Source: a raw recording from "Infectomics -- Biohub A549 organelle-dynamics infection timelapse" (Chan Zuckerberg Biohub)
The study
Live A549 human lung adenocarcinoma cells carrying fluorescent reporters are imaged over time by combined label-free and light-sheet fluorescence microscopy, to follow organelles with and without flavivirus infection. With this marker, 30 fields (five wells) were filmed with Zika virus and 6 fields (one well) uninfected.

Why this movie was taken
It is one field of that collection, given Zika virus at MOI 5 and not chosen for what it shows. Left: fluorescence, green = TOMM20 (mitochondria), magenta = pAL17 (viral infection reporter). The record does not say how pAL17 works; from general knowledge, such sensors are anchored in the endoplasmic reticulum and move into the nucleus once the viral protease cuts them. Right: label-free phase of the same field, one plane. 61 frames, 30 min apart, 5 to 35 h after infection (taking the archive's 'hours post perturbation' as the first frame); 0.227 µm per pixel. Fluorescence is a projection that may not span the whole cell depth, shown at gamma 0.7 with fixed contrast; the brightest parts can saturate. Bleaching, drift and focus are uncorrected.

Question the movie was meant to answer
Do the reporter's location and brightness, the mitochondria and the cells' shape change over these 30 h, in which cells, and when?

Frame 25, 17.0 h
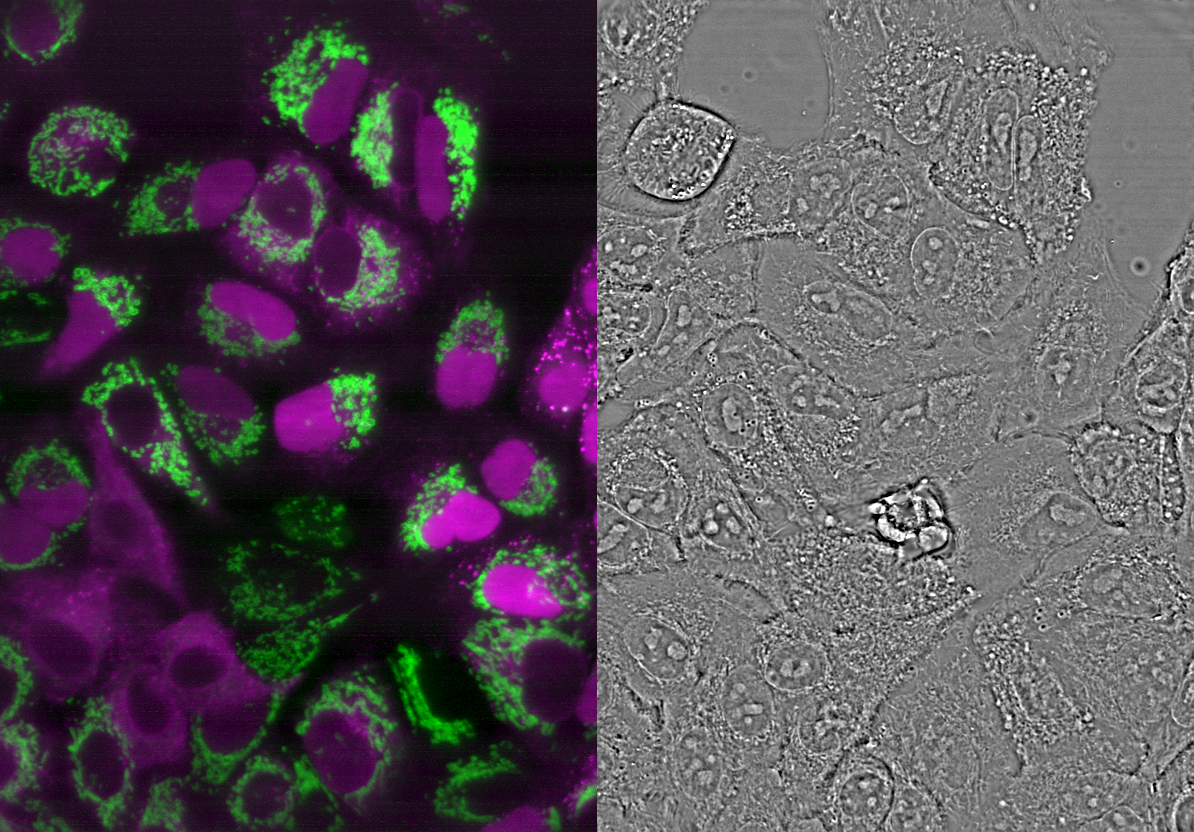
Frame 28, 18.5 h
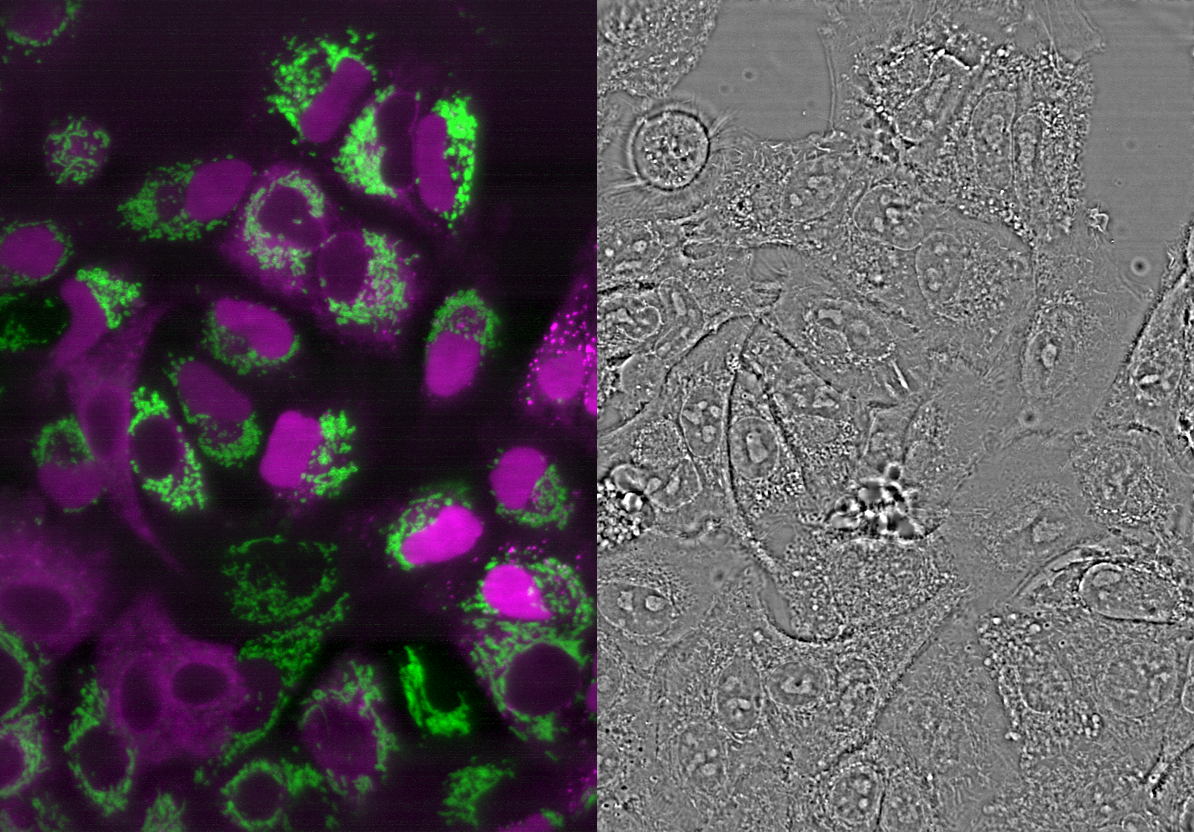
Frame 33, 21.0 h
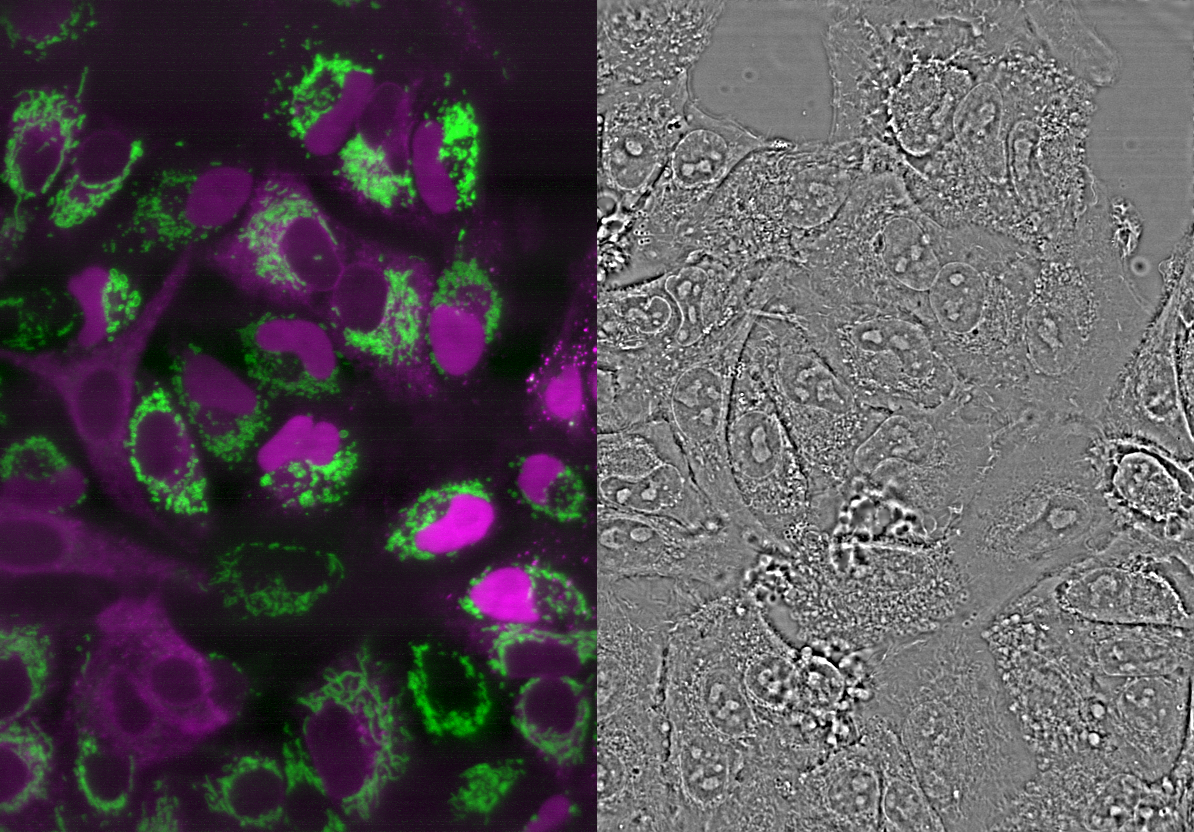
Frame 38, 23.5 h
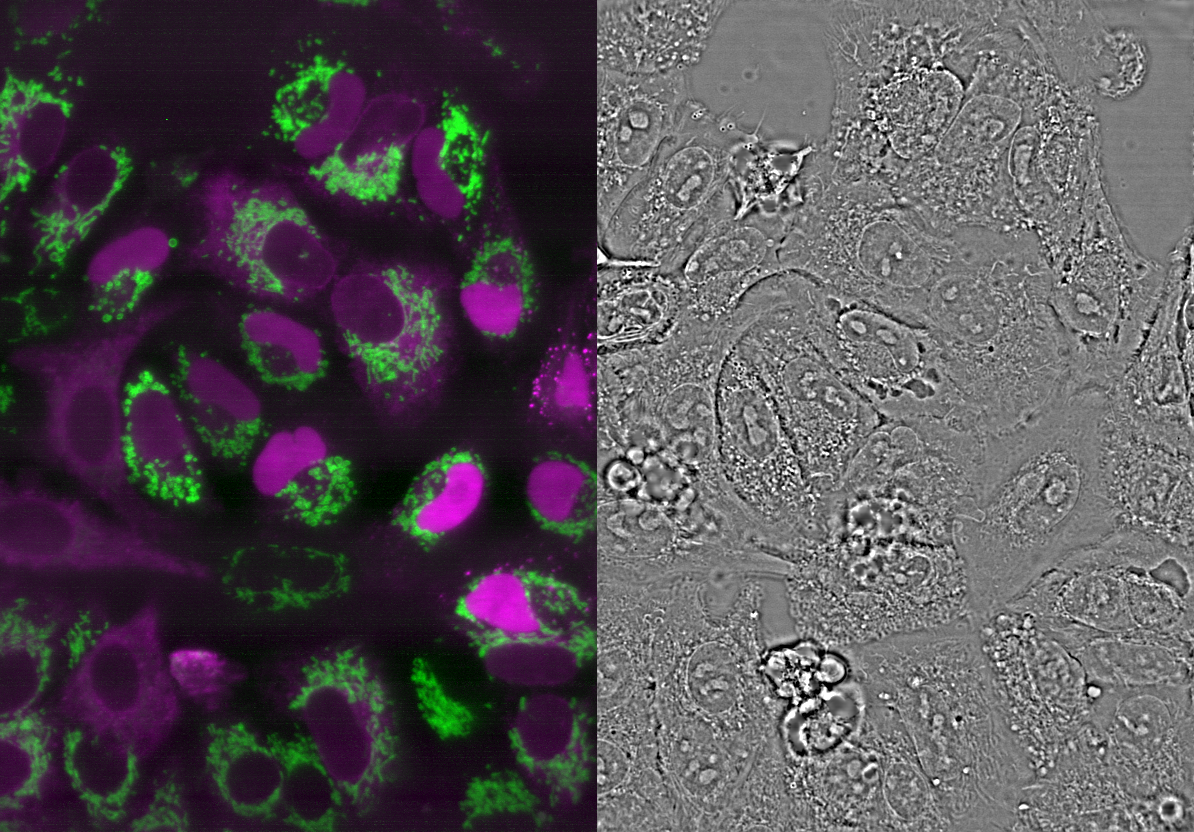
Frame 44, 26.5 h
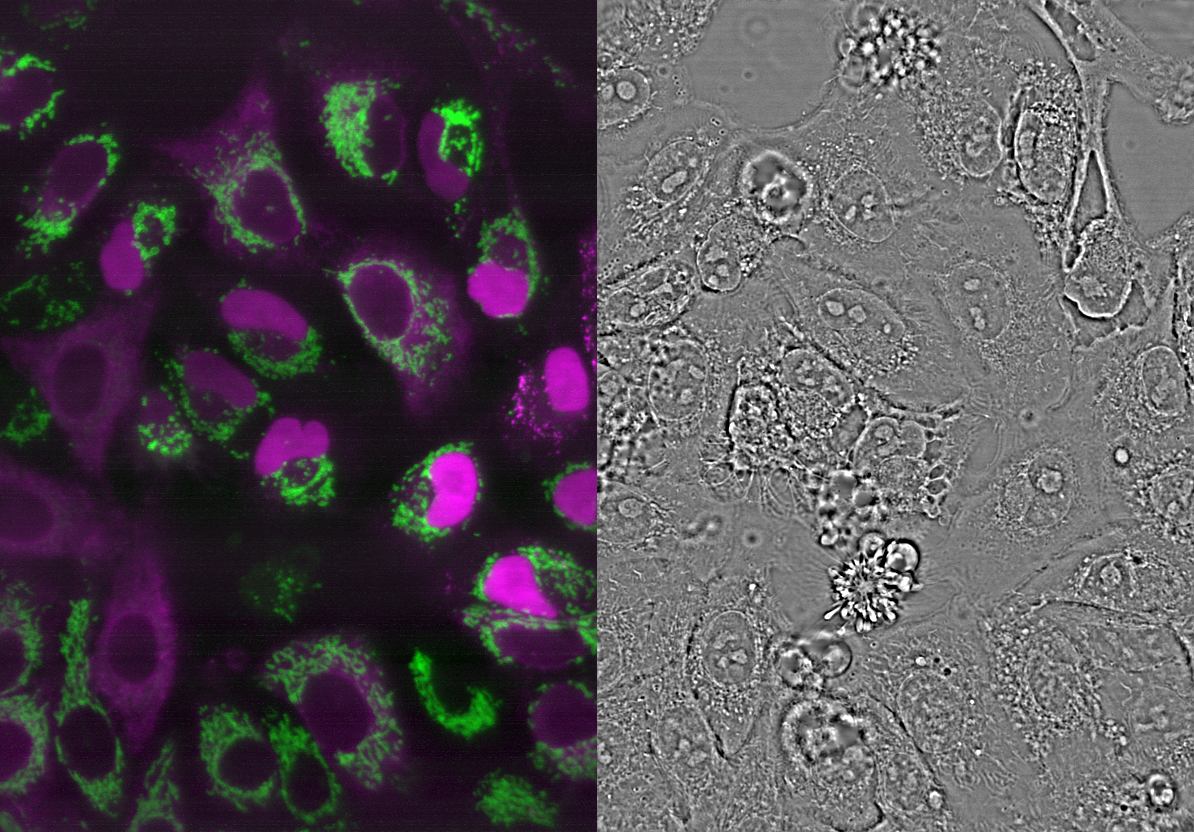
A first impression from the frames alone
Cells with the strongest nuclear reporter survive to the end, while pAL17-poor, excluding and moderate cells die. Seen: bleb-type deaths from 15.5 h fall among pAL17-poor, reporter-excluding and moderately nuclear cells. The brightest nuclei (adjacent pair, right-hand cell, puncta-rich cell) and the mid-cluster cell, strongly nuclear earlier, all persist to 35 h despite retraction. A simple link of more protease, then earlier death, would predict the opposite. Inference: survival may be needed to accumulate reporter (survivor bias), the virus may delay apoptosis in productive cells, or deaths may be bystander or unreported infections. Few cells, and reporter expression is a confounder.

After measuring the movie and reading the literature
Bright-reporter Zika-infected cells die too, less often here
In this film the 7 brightest nuclei carrying the Zika infection reporter all last to 35 h, but in 3 of 4 other infected fields at least one bright cell dies by the same abrupt blebbing, so brightness goes with a modest, unexplained survival trend and not with protection.

Question. Do cells with the strongest nuclear infection reporter outlive the rest, and does that mean protection or bystander killing?

Limits first. I could not adjust for each cell's starting reporter level, stain for virus, or score every cell in every field; fates were hand-checked, not blinded, in five infected fields.

In this field the description is largely right. Of 12 abrupt deaths, four were in pAL17-poor cells, two in reporter-excluding cells and six in cells with nuclear reporter. The bright nuclei, including the adjacent pair and the puncta-rich right-hand cell, are intact at 35 h. Among filled nuclei at 19.5 h, none of seven at or above 300 units died, against four of seven below (Mann-Whitney p=0.019 on intensity, Fisher p=0.07). So the contrast is largely between bright and moderate reporter-positive cells, not between infected and spared ones.

Outside this field the strict rule breaks in 3 of 4 fields. In A3 the second brightest nucleus blebs at frame 27 and another at 386 units dies about frame 47. In B2 a nucleus that had climbed to about 500 collapses at frame 55. In A4 a 478-unit nucleus dies at frame 49. In those fields 3 of 14 bright and 7 of 12 dimmer filled nuclei died (p=0.105).

A weaker trend survives, and it counts against calling this chance. B2 repeats it (all five deaths at 310 or below, five of six survivors at 368 or above); A4 and A3 do not. Pooled, 3 of 21 against 11 of 19 died (p=0.007; Mann-Whitney p=0.015). The cutoff was chosen afterwards and neighbouring cells are not independent.

The mechanism is untested. Brightness mixes reporter expression, cleavage, turnover and bleaching. The nuclear/cytoplasmic ratio leans the same way (3.9 survivors, 2.9 deaths) but not significantly (p=0.12), which in 40 cells decides little. pAL17-poor cells cannot report infection, so their deaths are no evidence for bystander killing.

Could the images produce it? Phase, not the projection, shows the deaths. But the projection may miss part of the cell depth, so a nucleus's brightness depends on its height and thickness; with bleaching and near-saturation of the brightest A4 nucleus, this could shift ranks. I compared cells at one frame to limit bleaching.

Nearest opened paper: PMC5850402, a similar reporter in A549, where most translocated cells die and under 10% of untranslocated ones do. PMC6912272 reports that Zika delays A549 apoptosis. What is left as new is the intensity trend alone.

Verdict: a true description of one field, not a rule; protection by high protease is not supported, nor fully excluded.

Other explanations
1. A real survival advantage of cells in which the virus is most productive (virus delays apoptosis). For: landmark trend, ratio leaning the same way, PMC6912272 reports delayed apoptosis in infected A549. Against: 4 bright deaths in 3 fields; brightness is not shown to measure virus. About 15%.

2. Survivor bias (cells must live to accumulate reporter). For: a B2 cell climbs from 210 to about 510. Against as the whole account: ranking at 19.5 h precedes the later deaths in the table. About 15% as main cause of the first reader's impression.

3. Bystander deaths. For: 4 of 12 deaths in the main field are pAL17-poor, 2 exclude the reporter. Against: 6 of 12 have nuclear reporter; pAL17-poor cells lack the reporter from frame 1 and so cannot report infection; PMC5850402 found under 10% death in untranslocated A549. Untested here. About 5% as the explanation of the pattern.

4. Artefact of projection, saturation or bleaching. Cannot make the deaths, which phase shows; could shift brightness ranks. About 5%.

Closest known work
PMC5850402 (opened; nearest): A549 with a cleavage-activated nuclear GFP reporter, Zika at MOI 10, live single-cell death timing. Same: cell line, reporter principle, death scored by transmitted light. It finds more than 50% of translocated cells dead within 16 h, about 80% by 40 h, under 10% of untranslocated cells. Differs: in the passages read, cells are graded translocated or not, not by intensity; clonal lines. What is left as new: only a brightness-survival trend within translocated cells, 40 cells in five fields.

PMC6912272 (opened): Zika delays apoptosis in A549 through Bcl-2 family proteins, population assays; no ranking of single cells in the passages read.

PMC7349056 (opened): RIG-I protects Zika-infected A549 from apoptosis, population level.

PMC9640912 (opened): dengue reporter in U2OS, nuclear signal rises over time; passages found do not relate it to death.

PMC6177207 (not opened; abstract only): survival of flavivirus-infected cells needs BCLXL.

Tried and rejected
- Automatic corpse detection by phase texture: also caught mitosis and retraction, in the control too. Most deaths used were checked by eye; main (40,250) rests on a reporter drop, a texture rise and an edge corpse, and is only probable.
- Automatic nucleus tracking: swapped cells, discarded. The guided tracks of a check also jump after some deaths, so fates come from strips where available.
- The point for the brightest A4 nucleus missed at frame 30 (336); the next sampled frame (984) was used.
- Seven cells of unverified fate excluded, then assigned both ways. Strips for checks could not be shown (picture limit), so some survivors rest on numeric tracks and sampled sheets.
- Full survival analysis including excluding and pAL17-poor cells, adjustment for starting reporter level, and the other three controls: not run.

